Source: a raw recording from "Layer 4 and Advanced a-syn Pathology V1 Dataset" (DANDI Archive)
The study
Alpha-synuclein preformed fibrils, which seed Lewy-like aggregates, were injected into mouse primary visual cortex (V1), and neuronal calcium was imaged there in vivo months later. The files do not say whether a given mouse got fibrils or was a control.

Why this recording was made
It is one of many, collected to follow V1 activity at an advanced stage (Thy1-jRGECO1a mice, 11-13 months after injection). This is live mouse 1232 at 12 months, in a visual stimulation run labelled DG (read as drifting gratings); stimulus times are not stored. Two-photon imaging of jRGECO1a, a red calcium indicator in excitatory neurons: it brightens when they fire and does not label aggregates. Left: fluorescence. Right: same field, dF/F above each pixel's 30th percentile, 0% black to +38% white; fine speckle is noise, embossed edges are tissue motion. The clip is 59.6 s, 150 frames, each averaging 4 raw frames (10 Hz; 670-1269 of 1500), so brief events are blurred. Frames were rigidly aligned (up to 5 px) and smoothed; bleaching was not corrected. Scale not recorded; the view may be rotated or mirrored. Nobody chose it for its content, so it may be uneventful.

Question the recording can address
Which parts of the field, if any, change in brightness during the run, when, and are changes shared or separate?

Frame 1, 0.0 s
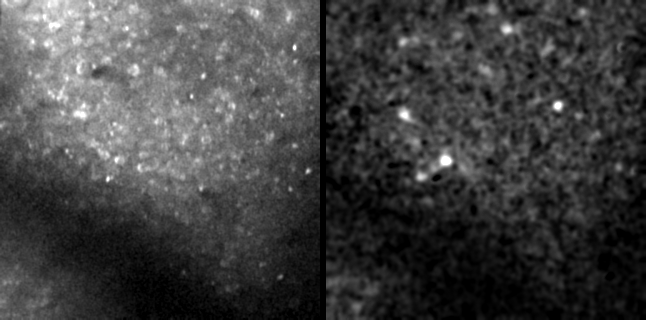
This is a patch of primary visual cortex in a living mouse, where excitatory neurons carry jRGECO1a. When such a neuron fires, calcium enters through voltage-gated channels and the indicator brightens within tens of milliseconds. It then fades as pumps and buffers clear the calcium, with a half-decay near 0.4 s in V1 [PMC4846379], so a bright cell reports recent spiking. In healthy V1, each neuron prefers certain grating orientations, so a stimulus normally recruits a sparse subset. The wider study asks how advanced alpha-synuclein pathology alters that activity, but this animal's treatment is unknown and aggregates are not labelled.

Some cell bodies appear as pale rings around darker centres, as expected when a nuclear export signal keeps the indicator out of the nucleus. They sit in diffusely bright neuropil of dendrites and axons. The broad dark band is probably the shadow of an overlying blood vessel, so silence of single cells there cannot be judged.

At this moment a handful of compact spots stand well above their own baseline, against neuropil that is itself raised by about 9%. The spots are probably cell bodies or thick processes, and one has a short tail resembling a dendrite. A dark mark in the dF/F beside the brightest pair could reflect slight tissue displacement, so that pair needs confirmation over time. A single frame cannot show whether these cells are answering a grating or firing spontaneously.

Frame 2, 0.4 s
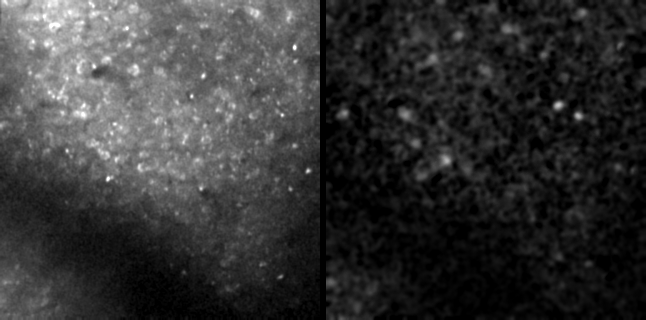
The cells active at the start are now clearing calcium. The brightest spot, its partner and the tailed cell all fade in place within 0.4 s, as expected when spiking stops or slows and pumps and buffers remove calcium from the indicator. The first two lie beside the dark mark that raised doubt about motion; their fading without shifting makes calcium signals more likely, though slight focus drift remains possible.

The cells do not all follow one time course. The compact spot on the far side of the field keeps more of its signal, while its close neighbour, barely raised before, brightens, as does another spot near the opposite edge. These neurons were probably recruited later, so activity is passing between small subsets.

The neuropil also dims across the field, from about 9% to 4% above baseline. That shared fall could reflect waning axonal and dendritic input, or a small focus change. Neither pattern can be tied to a grating.

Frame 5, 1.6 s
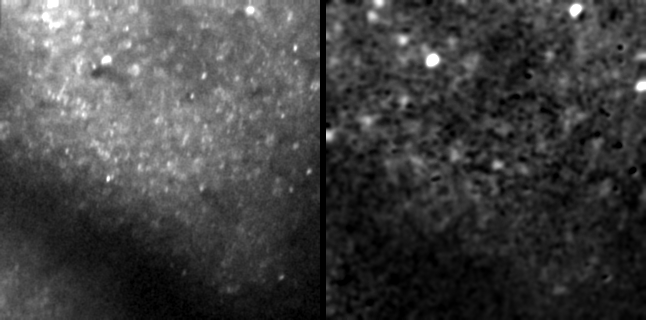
A new, stronger group of neurons probably comes on after a brief lull. At 0.8 s most earlier signals have faded and the neuropil is near baseline. By 1.2 s a cell next to the dark patch (a small unlabelled gap in the tissue, probably a vessel, and not the earlier dF/F mark), another near the upper border and one at the side border brighten. All three are stronger by 1.6 s, with at least two at or near the top of the +38% scale. A climb sustained over about 0.8 s suggests repeated spiking, with calcium entering faster than it is cleared. The neuropil rises too, from about 2% to 9%, consistent with wider axonal and dendritic input.

The tissue also moves: a ring-shaped cell near the dark patch loses its outline, fine structure loses over a tenth of its contrast, and small dark marks appear in the dF/F. A depth shift could therefore produce some of the brightening, especially the diffuse part. The mouse may have moved; in other mice, running boosts V1 responses [PMC3661981], so movement and firing could be linked. A grating remains equally possible.

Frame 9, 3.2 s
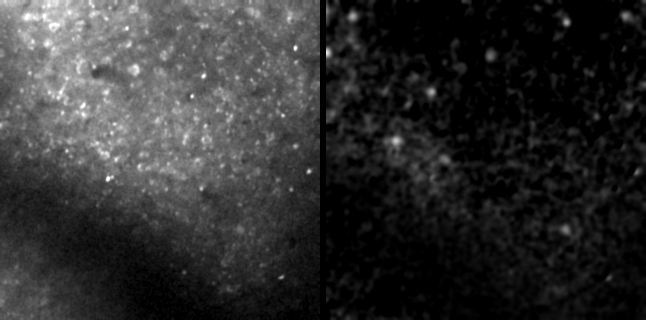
The active group turns over again: the earlier cells clear their calcium while a new small set fires. The bright cell beside the dark patch stays strong to 2.0 s, is smaller but still bright at 2.4 s, and is near baseline by 2.8 s. Ring-shaped somata and fine puncta are sharp again by 2.4 s, so the tissue has largely returned to its earlier depth. Because this cell outlasts that return, its signal was probably real calcium; the cells at the upper and side borders dim as focus recovers, so theirs is less certain.

Near the vessel shadow, one cell is bright by 2.4 s, a neighbour and a more distant cell peak near 2.8 s, and most are fading at 3.2 s. The neuropil around the first two stays mildly raised, perhaps reflecting shared local input. Elsewhere neuropil falls again between 2.8 and 3.2 s with focus apparently steady, which favours waning input over motion.

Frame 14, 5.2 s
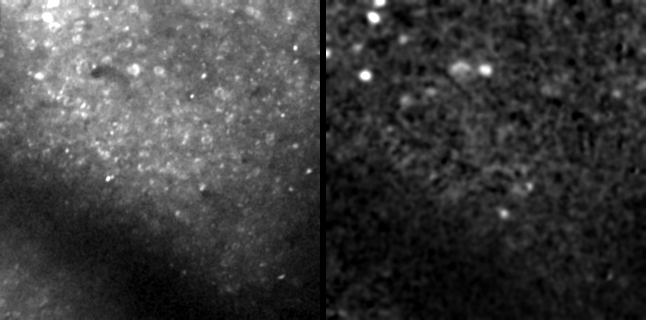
A new group of neurons joins in step by step after a near-silent moment, and the neuropil follows late. At 3.6 s most earlier cells have cleared their calcium. One cell toward the side border starts to rise by 4.0 s, reaches the top of the scale by 4.4 s and stays there to 5.2 s. Holding that level for about 0.8 s probably takes continued spiking, because calcium clearance would otherwise dim it. A cell near the upper border climbs over the same period. A large soma near the dark patch rises more slowly, while its neighbour is faint at 4.8 s and bright by 5.2 s. Another cell near the vessel shadow also lights up by 5.2 s.

These staggered onsets suggest separate firing histories, perhaps with partly shared input. Neuropil rises broadly only at 4.8-5.2 s, consistent with wider synaptic and axonal activity. Slight motion could add to that diffuse rise, but the first cells brightened before it, with focus apparently steady. A grating or arousal could be driving this.

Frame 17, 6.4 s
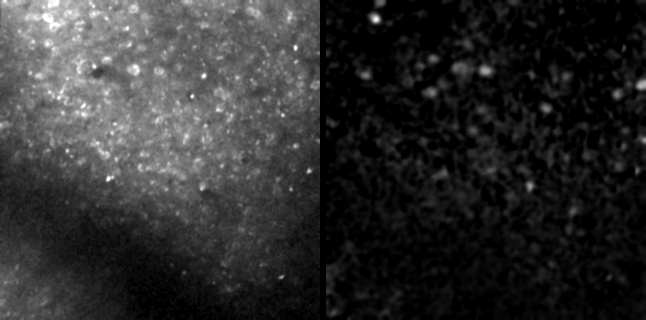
The shared rise in activity passes its peak, and individual neurons drop out at different times. Neuropil is strongest around 5.6 s, eases by 6.0 s and falls sharply across the field by 6.4 s, probably as synaptic and axonal activity wanes. A small brightness or depth change could add to so uniform a fall, although puncta and ring-shaped somata stay sharp.

The side-border cell that led the group dims steadily from 5.6 s, and the cell near the vessel shadow is near baseline by 6.0 s. The large soma's neighbour holds until 6.0 s, and the upper-border cell stays bright, so these two probably keep spiking longer.

Recruitment continues meanwhile. A cell near the opposite border and one above the shadow are bright by 5.6 s and weaker by 6.4 s. Two more rise later, one at that border by 6.0 s and one further inward by 6.4 s. Because the last brightens against the general fall, separate firing explains it better than a shared artefact. No grating link can be established.

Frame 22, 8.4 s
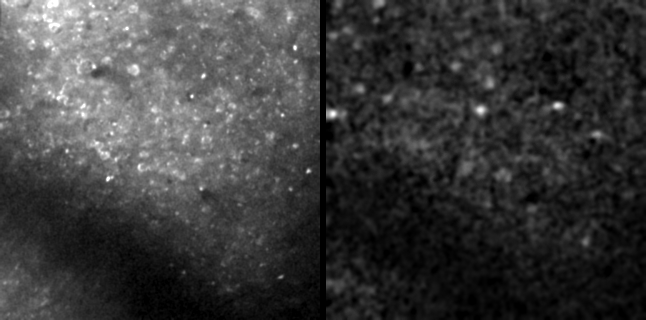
The network drops into a brief lull and then recruits a new group of neurons, with the neuropil again rising late. By 6.8 s most of the earlier cells have largely cleared their calcium, and neuropil away from the vessel shadow sits at or below baseline through 7.2 s. Puncta and somata stay sharp, which favours reduced synaptic and axonal activity, although a small depth or brightness change remains possible.

A few neurons bridge the lull. The inward cell recruited at 6.4 s stays bright to 7.6 s, then fades as a close neighbour brightens by 8.0 s, so these two probably fire separately. A central cell climbs slowly from about 7.2 s to a peak at 8.4 s, suggesting accumulating spikes, and a side-border cell joins by 8.0 s.

Neuropil recovers first in a local patch, perhaps dendrites or axons sharing input, then broadly at 8.0-8.4 s. New dark marks at 8.4 s suggest slight motion, which may add to that diffuse rise. A grating or arousal could drive this second wave.

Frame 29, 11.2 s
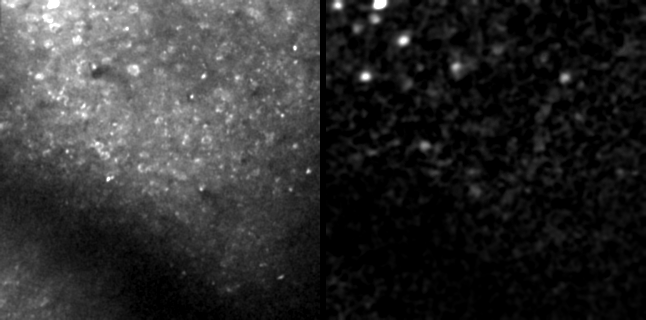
The active group passes from neurons near the vessel shadow to a strongly firing set near the upper border, while the shared neuropil activity collapses. The central cell fades by 9.2 s as another lights up nearer the shadow. By 9.6 s that cell has bright neighbours, and the neuropil is still raised. By 10.4 s they have largely cleared their calcium, and several upper cells, including one at the border, reach the top of the scale.

These cells then diverge: one fades by 11.2 s, one dims more slowly, the border cell stays bright, and another closer to the side strengthens. The large soma near the dark patch stays raised too, with a soft flare that may be dendrite or local neuropil.

Neuropil falls from about 9% to under 2% above baseline by 11.2 s although these somata remain active, so a few neurons can fire strongly without broad input staying high. The tissue under the vessel shadow dims too. Puncta and cell outlines lose under 2% of their contrast, so weaker light or a depth shift can explain little of the fall; waning shared input is likelier.

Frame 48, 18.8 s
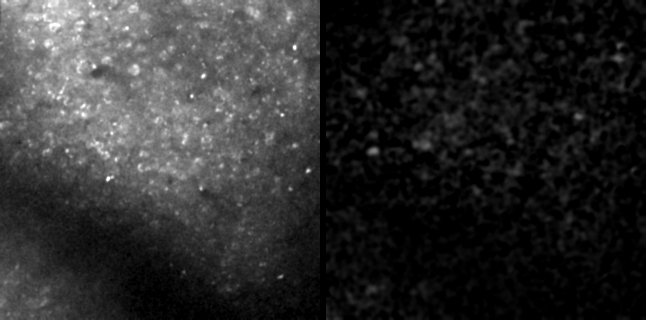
The cortical patch goes through another partial wave of activity and then falls quiet. As neuropil recovers mildly by 12.4 s, most of the upper cells are clearing calcium. By 13.6 s other upper cells and one below the dark patch fire strongly, while a local neuropil patch with an elongated bright element rises, perhaps dendrites sharing input.

One upper cell that was bright at 11.2 s nearly fades by 13.6 s and is strong again at 15.2 s, so the same neuron probably fires in separate bouts. The upper-border cell remains active to 15.2 s, and a cell near the vessel shadow joins then.

Neuropil drops to baseline by 16.4 s, yet two neighbours toward the opposite side fire, followed by others there at 17.6 s. By 18.8 s only weak signals remain, including a modest return of the cell near the shadow. Somata and puncta keep nearly all their contrast through the neuropil drop, which favours reduced firing over defocus or weaker light. These bouts cannot yet be tied to a grating.

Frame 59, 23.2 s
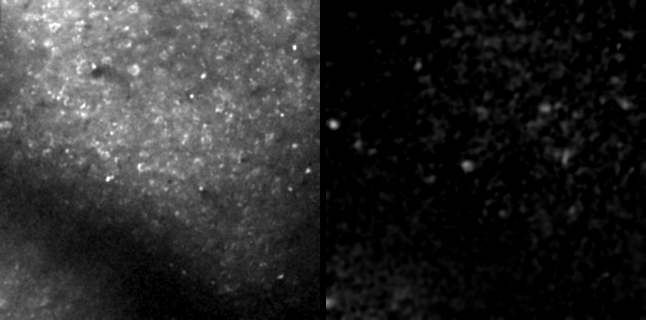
The sparse network re-engages one neuron at a time, then broad neuropil activity collapses and takes most signals with it. By 19.6 s one cell above the dark patch and another toward the opposite side light up. By 20.4 s several more are modestly raised, and one near the upper border still signals at 20.8 s with a short streak that may be its dendrite. A border cell climbs from weak at 20.8 s to near the top of the scale at 21.6 s, when an inward cell and an upper-border cell are also bright. The same three were raised together at 9.6 s, which hints at a drive that recurs.

By 22.4 s neuropil has dropped about 10%, its steepest fall so far. Puncta and cell outlines keep their contrast within about 1%, so light, detection and focus held, and axons and dendrites probably went quiet together. The tissue under the vessel shadow dims by the same fraction, as expected if its faint light also comes largely from labelled neuropil. A ring-shaped soma near the shadow, raised at 20.4-20.8 s, rises again by 23.2 s and a cell at the opposite border brightens, both before the neuropil recovers, which favours real firing.

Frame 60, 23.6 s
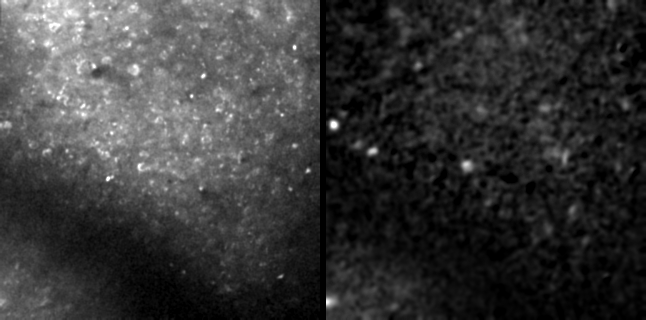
Shared neuropil activity returns, and a few neurons are now clearly firing above it. The rise, about 5% in 0.4 s, covers nearly the whole field, including the tissue under the vessel shadow. Puncta and cell outlines barely change contrast through the dip and recovery, so more light cannot explain it; a broad return of axonal and dendritic activity is likelier. In other mice, V1 neuropil is known to fluctuate coherently over 200 micrometres [PMC5519560].

Against that shared lift, the ring-shaped soma near the shadow and the cell at the opposite border climb further. A neuron close to that border, weak at 23.2 s, becomes bright within 0.4 s, and a cell across the shadow strengthens too. An inward cell barely changes while its surroundings rise, so its calcium may be clearing. These unequal changes point to separate firing on top of the shared input. Small dark marks near the shadow may reflect slight residual motion.

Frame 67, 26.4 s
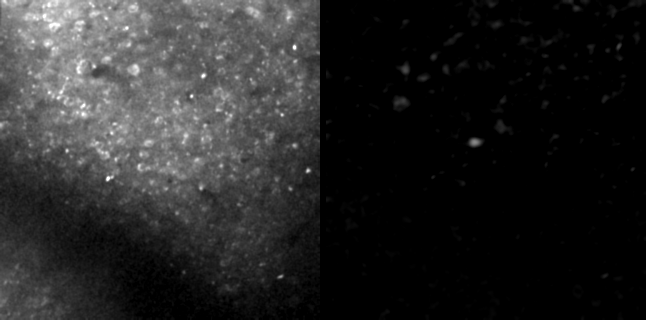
Firing passes from the cells that emerged from the last dip to a small cluster near the dark patch, before a second broad neuropil drop. The cell at the opposite border is still bright at 24.0 s but largely cleared by 24.4 s, and its neighbour fades with it. The ring-shaped soma near the shadow declines more slowly and is near baseline by 25.6 s, suggesting its spiking tapered later.

Below the dark patch, an elongated signal rises at 24.0 s and peaks at 24.4 s, perhaps a soma with part of its dendrite. As it fades, a close neighbour, faint at 24.8 s, becomes the strongest cell by 25.6 s, so the two probably fire separately. That neighbour also fired at 13.6 s, with the same central neuropil patch that is raised again now, so this small pattern has recurred after 12 s. A side-border cell is raised then too.

By 26.4 s neuropil falls about 7%, the tissue under the vessel shadow with it. Puncta and cell outlines lose at most half as much, so a small light or focus change can explain only part, and waning shared input is likely. One central cell brightens against that fall, which favours real firing.

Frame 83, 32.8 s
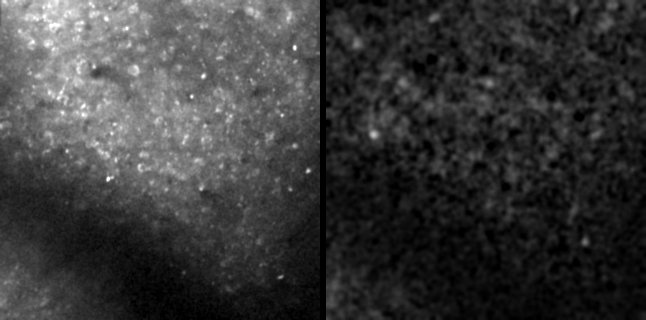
Activity stays sparse and keeps changing hands between single neurons, until the neuropil rises broadly at 32.8 s. The central cell that brightened against the last dip has cleared by 27.6 s. A cell toward the side border is then raised through 28.4 s, while the neuropil rises and falls around it. By 29.6 s other neurons near the centre and the shadow have taken over.

Below the dark patch, three separate cells are brightest in turn at 30.8, 31.6 and 32.8 s. Their different positions favour individual firing over one lingering transient or a moving artefact, though the order may be chance. An upper cell stays modestly raised across those same samples, and a small cell on the far side, active at 27.6-28.4 s, returns at 30.8 s.

The final lift, about 5%, is shared by the tissue under the vessel shadow. Puncta and cell outlines keep their contrast, so more light cannot account for it; wider synaptic and axonal input is the likelier cause, although small dark marks show slight motion. Which stimulus was present, if any, is not recorded.

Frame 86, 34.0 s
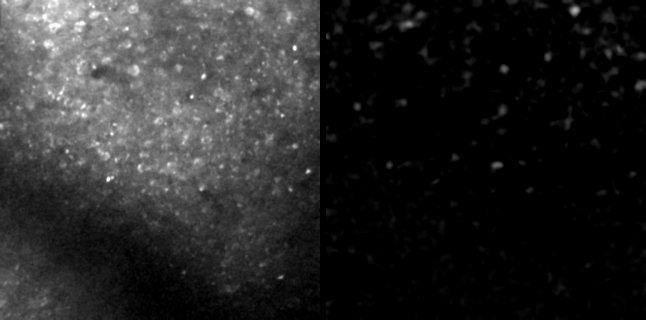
A new, scattered set of neurons fires as the raised neuropil subsides, and a third sharp neuropil drop then leaves the strongest of them standing alone. The cell below the dark patch that was brightest at 32.8 s clears its calcium by 33.6 s, while an upper-border cell jumps to near the top of the scale by 33.2 s and stays bright to 34.0 s, probably through repeated spiking. The same cell was raised at 9.6, 21.6 and 29.6 s, always a multiple of 4 s apart.

Near the vessel shadow, three neighbours follow different courses: one peaks at 33.2 s and is almost gone by 34.0 s, while the other two strengthen to 33.6 s. One of those is still clear at 34.0 s, so their firing is probably separate despite their closeness.

Neuropil falls about 8% from 33.2 to 34.0 s, with the shadowed tissue following. Puncta and cell outlines keep their contrast, so light, detection and focus held; the broad input probably waned.

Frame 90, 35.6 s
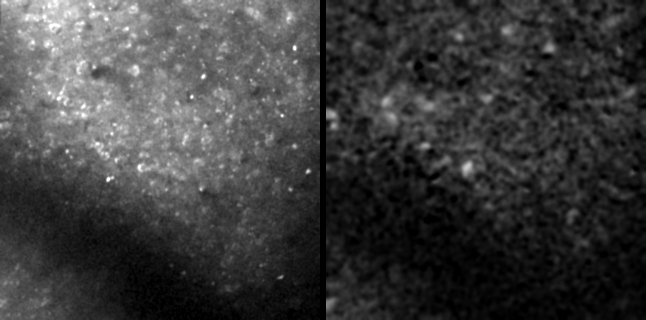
A few neurons keep signalling through the neuropil trough, and a new group then fires below the dark patch and beside the vessel shadow. At 34.4 s the neuropil dips further, yet a central cell strengthens with a short tail, probably its dendrite, before fading by 35.2 s. The cell near the shadow that was clear at 34.0 s has almost gone, consistent with calcium clearance.

A neuron below the dark patch emerges by 34.8 s and is strong at 35.2 s, as neuropil recovers across the field and under the shadow. The recovery reaches about 12%, while puncta and cell outlines change contrast by only about 1%, so returning input explains it better than returning light. By 35.6 s a close neighbour joins the new cell, and the surrounding neuropil rises more than tissue elsewhere, perhaps through shared local input. A ring-shaped soma beside the shadow goes from faint to the brightest cell within 0.4 s, favouring a rapid bout of spiking. Dark marks at the dark patch suggest slight motion, so the local neuropil reading is tentative.

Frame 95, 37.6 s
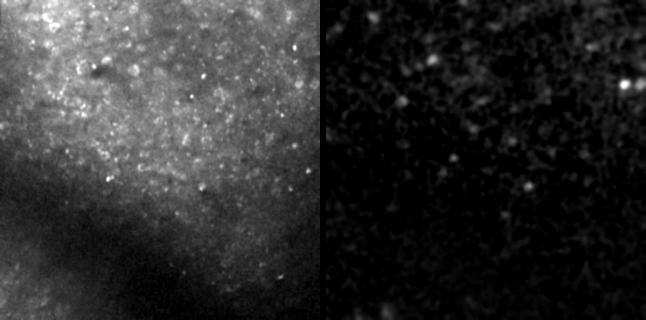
Firing passes from the neurons below the dark patch and beside the vessel shadow to a pair at the side border farthest from that patch. The ring-shaped soma at the shadow builds to the top of the scale at 36.0-36.4 s, which probably needs repeated spiking, then clears its calcium by 37.2 s. Below the dark patch, one of the two neighbours jumps to a similar level at 36.0 s and holds to 36.4 s, while another nearby cell peaks at 36.0 s and is nearly gone by 36.8 s. They probably share a period of excitation but stop spiking separately.

The first border cell is faint at 36.8 s and near the top of the scale by 37.2 s; its neighbour is clear only at 37.6 s. Both stand out as rounded somata in the fluorescence, and a cell beside the dark patch also rises. That cell, the second border cell, one above the shadow and an upper cell were also raised around 5.6-6.0 s, 32 s earlier, as if one input pattern had returned. Neuropil falls about 7% meanwhile, while fine structure loses under 3% of its contrast, so input probably wanes and a small depth shift remains possible.

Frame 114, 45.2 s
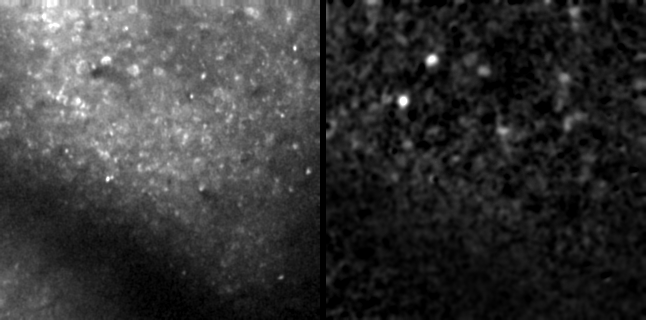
The network fires in separate sparse bouts between troughs of broad neuropil activity. At 38.8 s the border pair is gone and neuropil is about 10% below its last peak, the shadowed tissue with it; 42.4-42.8 s looks much the same. Fine structure loses only 1-2% of its contrast in these troughs, so they are probably real lulls in axonal and dendritic activity. By 40.0 s a cell at the shadow's edge, two neighbours below the dark patch and one toward the far side are firing, with a diffuse neuropil rise that may reflect shared input. By 41.6 s these have largely cleared their calcium, and a different far-side cell and one near the upper border are bright, the same pair that lit together at 9.6 and 21.6 s.

The shadow-edge cell returns by 43.6-44.0 s. At 45.2 s two cells, one beside the dark patch and one below it, reach the top of the scale. Both were also raised at 13.6 s, 32 s earlier, again with the central patch. However, fine structure loses up to 14% of its contrast at 44.4-45.2 s, so a depth change could inflate this pair and makes the neuropil rise uncertain.

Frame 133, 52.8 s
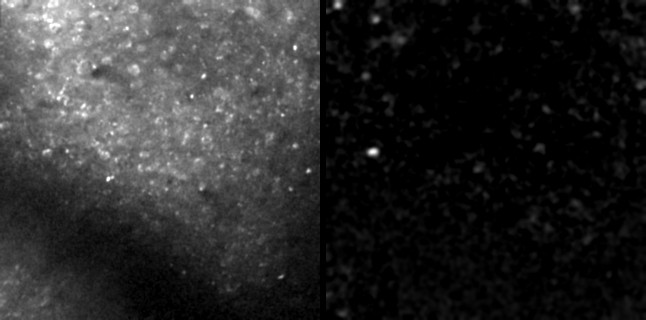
Single neurons keep firing in brief, separate bouts, and some of them re-engage seconds apart. The pair that was strongest at 45.2 s has faded by 46.4 s, but both cells remain faintly raised in place. Puncta are sharp again by then, so some of their signal was probably real calcium rather than only a depth shift.

Above the dark patch, an upper cell is bright at 46.4 s, absent at 47.6-50.4 s and back at 51.6 s. A neuron near the vessel shadow is moderately raised at 48.8 s, only weakly so near 51.2 s, then near the top of the scale at 52.8 s, about 4 s after its last clear signal. Between these bouts, a rounded soma on the far side peaks at 47.6 s and is weak by 48.8 s; an upper cell on that side is brightest at 50.0 s, as it was at 17.6 s, about 32 s earlier.

The neuropil lows at 46.4 and 50.4 s include the shadowed tissue, but at 52.8 s that tissue is slightly raised while neuropil elsewhere is low, so no uniform brightness loss is at work. The spacing of the bouts, in steps near 4 s, suggests a paced drive such as a grating cycle, though no stimulus times confirm it.

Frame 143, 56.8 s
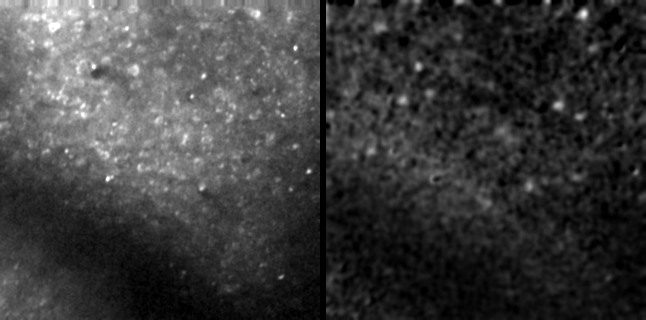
The network keeps re-engaging individual neurons in separate bouts before a broad neuropil rise, with slight tissue movement, overlays the weaker signals. The neuron near the vessel shadow that was near the top of the scale at 52.8 s has largely cleared its calcium by 53.6 s, is undetected at 54.0-54.8 s, then fires again from 55.6 s to a new peak at 56.0-56.4 s. That supports my earlier reading of repeated bouts, with a little over 3 s between peaks.

On the far side, one cell peaks at 53.6 s and fades as another brightens by 54.8 s. The first had lit with the same upper-border cell at 9.6, 21.6 and 41.6 s, so these two respond together in a repeating order. The second cell peaks at 55.2 s with a small, fainter companion that could be a neighbour or its process. A side-border cell is also bright then, while a spot beside the dark patch stays raised from 54.8 to 56.8 s, probably through continued spiking.

At 56.8 s two more spots appear below the dark patch, and neuropil rises through 6% with the shadowed tissue. Fine structure keeps nearly all its contrast, so most of that rise is probably wider input, though the small shift may add to it.

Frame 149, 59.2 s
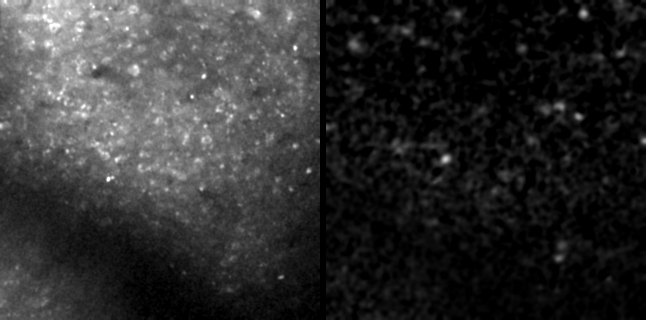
The network recruits one more sparse group, and firing then passes between close neighbours near the vessel shadow as neuropil activity wanes. The two faint cells below the dark patch reach or approach the top of the scale by 57.2 s, together with a central neuron. All three hold to 57.6 s and fade by 58.4 s, suggesting a shared period of excitation. One of them and the central site were also raised together at 13.6, 25.6 and 45.6 s, so this group returns 12 or 32 s apart. Their strong rise supports real calcium signals at the spots that motion left uncertain at 56.8 s.

Beside the shadow, one cell peaks at 57.6 s and fades as a neighbour starts to brighten. This neighbour is at the top of the scale at 58.4-58.8 s, so it probably spiked repeatedly; at 59.2 s it is fading but still clearly raised. On the far side, a faint ring at 57.2-57.6 s fits a soma with an indicator-free nucleus.

Neuropil falls about 5% by 58.8-59.2 s, under the shadow too, while fine structure loses under 1% of its contrast, so waning input explains it better than weaker light. Across the run, somatic activity stays sparse, yet its timing follows a 4 s cycle, as expected of a repeating stimulus.

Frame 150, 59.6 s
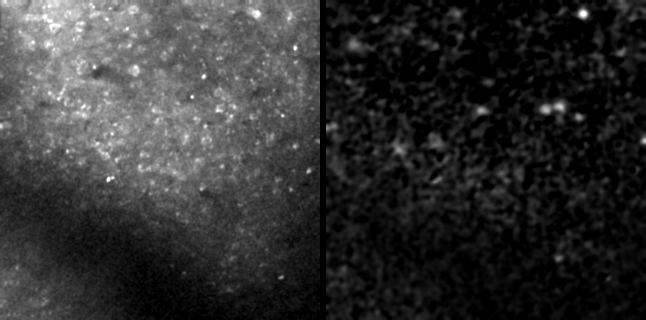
Firing shifts once more to a different sparse set as the clip ends. Toward the far side, two adjacent neurons that were faint at 59.2 s brighten together, probably sharing input, while their close neighbour holds steady. One of the two had also brightened at 55.2 s, about 4 s before, in keeping with the cycle that paces this run. The upper-border cell, at a bright soma, strengthens too, and a central cell emerges from near baseline. Meanwhile the bright cell near the vessel shadow drops from 25% to 10% above baseline within 0.4 s. That is close to the 0.39 s half-decay of jRGECO1a in V1 [PMC4846379], so ordinary calcium clearance after spiking stops explains it. The faint streak beside it at 59.2 s runs straight along a scan line, so it is more likely an artefact than a dendrite.

Neuropil stays low and the somata stay sharp, so these opposite changes favour separate firing over a shared brightness or depth change. Whether the last cells kept firing cannot be known, nor can a pathology link be drawn.

